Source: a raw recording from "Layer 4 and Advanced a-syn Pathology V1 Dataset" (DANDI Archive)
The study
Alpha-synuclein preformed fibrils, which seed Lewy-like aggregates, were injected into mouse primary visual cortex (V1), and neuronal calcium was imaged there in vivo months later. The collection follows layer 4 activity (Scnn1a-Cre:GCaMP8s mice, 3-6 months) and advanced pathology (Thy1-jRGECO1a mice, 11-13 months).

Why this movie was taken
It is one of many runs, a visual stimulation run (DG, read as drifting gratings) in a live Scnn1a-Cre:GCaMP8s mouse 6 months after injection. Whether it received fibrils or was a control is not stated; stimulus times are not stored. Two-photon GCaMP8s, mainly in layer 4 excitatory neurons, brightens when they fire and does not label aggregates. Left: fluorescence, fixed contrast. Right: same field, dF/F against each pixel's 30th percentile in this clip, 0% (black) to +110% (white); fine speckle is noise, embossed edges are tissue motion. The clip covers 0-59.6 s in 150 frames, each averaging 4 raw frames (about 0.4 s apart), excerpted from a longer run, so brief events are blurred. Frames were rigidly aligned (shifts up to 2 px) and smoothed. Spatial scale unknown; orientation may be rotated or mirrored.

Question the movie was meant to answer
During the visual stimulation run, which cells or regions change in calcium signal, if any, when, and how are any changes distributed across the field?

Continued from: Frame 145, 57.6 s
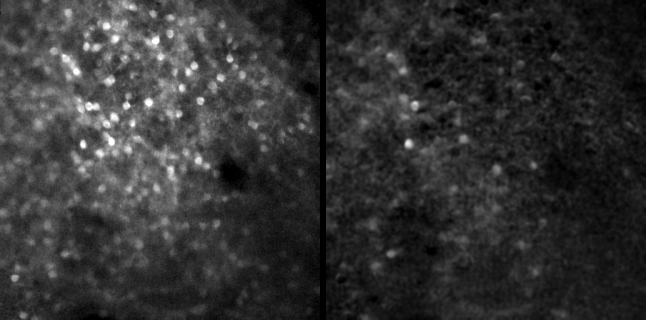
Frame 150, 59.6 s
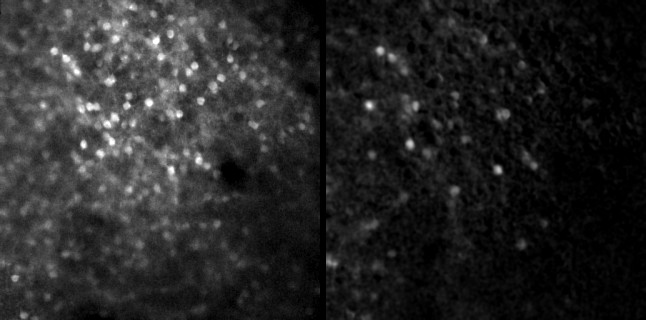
Layer 4 recruits another scattered set of neurons as the shared signal peaks and drains away. At 58.0 s neuropil brightens broadly, most along the flank facing away from the vessel, while an upper-flank soma, one outside the flank and one below the dense group become clear. The two flank-side cells strengthen by 58.4 s, and a cell at the dense group's lower edge climbs to 58.8 s. These cells also brighten in raw fluorescence, and they strengthen or hold as neuropil falls, so spike bursts are likelier than background. Shared flank input could have recruited them, with a grating or arousal as possible triggers.

The mid-group cell climbs further to 58.0 s before fading, which confirms that it was spiking. The lower-flank neuron stays strong to the end with only slight easing, so its long run of firing has not clearly finished.

By 59.2 s neuropil has lost about 18% from its peak and is near the typical level of the movie, with sparse tissue darkest. Shared input is probably fading after its onset response. Embossed edges cross the dense group, so tissue motion makes weak new signals there uncertain.

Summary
Layer 4 excitatory neurons receive thalamic visual input and excite one another, while inhibition probably keeps their firing sparse. Over this minute they fired in overlapping, changing sets while most labelled neighbours stayed near baseline. One sparse-region soma dominated at 0.0 s, and scattered dense-group cells took turns until 13.2 s. From 24.8 s an upper dense-group soma stayed active for about 10 s, and many cells joined around 33.6 s. After a lull from 36.4 to 38.4 s, activity rebuilt by 42.4 s, concentrated on the dense-group flank facing away from the vessel, where it remained prominent. Responses of several seconds probably reflect repeated spiking. Beneath this turnover, the neuropil pulsed field-wide about every 4 s, dipping near 8.4, 12.4, 16.8, 24.4, 32.8, 36.4, 40.4, 44.4, 48.8 and 56.8 s and then rebounding; some dips, as near 28 s, were weak or missing. Steady bright somata lost much less than neuropil in these dips, so shared activity probably fell, rather than illumination. Rebounds at 13.6 and 21.2 s coincided with tissue movement, which blurred but probably did not create them.

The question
The movie answers this partly. It shows scattered individual neurons changing in turn throughout the clip: compare the active cells at 0.0, 21.2, 34.8, 49.6 and 59.6 s. Most lie in or around the dense group, where more labelled cells are available, with isolated responders in sparse tissue; from 42.4 s, activity also gathers on one flank. Somatic onsets are not random in time: about 59% fall within one 1.2 s window of the 4 s cycle (30% expected), just as neuropil rebounds. This is what a grating series with a 4 s period would produce, since gratings drive V1 neuropil reliably (PMC5519560), including that of Scnn1a-Cre layer 4 cells (PMC6971207, phase-reversing gratings). A second grating run in this mouse and one in another mouse show a 4 s neuropil rhythm too; it is weak or absent in two further grating runs and in a spontaneous run. The link to stimuli remains an inference, because their times are missing. Which grating drove which cell, and any effect of fibrils, cannot be read.

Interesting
First, flank neurons were recruited together repeatedly after 42.4 s, and active cells lay closer together than random draws of responsive cells at 45.6, 54.4 and 58.0 s. They may share input, tuning or recurrent connections; tuning in mouse V1 is weakly clustered (PMC4974656). I am fairly sure of the clustering, but not of its cause. Neuropil-corrected correlations across repeated gratings, with holographic stimulation of single members, would test this.

Second, the active set usually carried over from one 4 s cycle to the next, but was almost wholly replaced near 21 s and 41 s. The sparse-region soma shows this: it fired on and off until about 22 s, with peaks at 0.0, 7.2, 9.6, 13.6 and 20.8 s, then stayed mostly quiet. A change in stimulus block or brain state could reset the set. Confidence is moderate for the pattern and low for the cause; stimulus logs with running and pupil recordings would separate them.

Third, some somata that stayed bright in raw fluorescence showed little dF/F or appeared as dark holes while neuropil was raised. At 22.8-23.6 s a depth shift explains many, but the hole beside a very bright cell around 42.4-44.0 s may be a quieter neuron. Bright, unchanging cells may carry more indicator, fire steadily or have raised resting calcium. Lifetime calcium imaging, cell-attached recording and later aggregate staining could separate these.

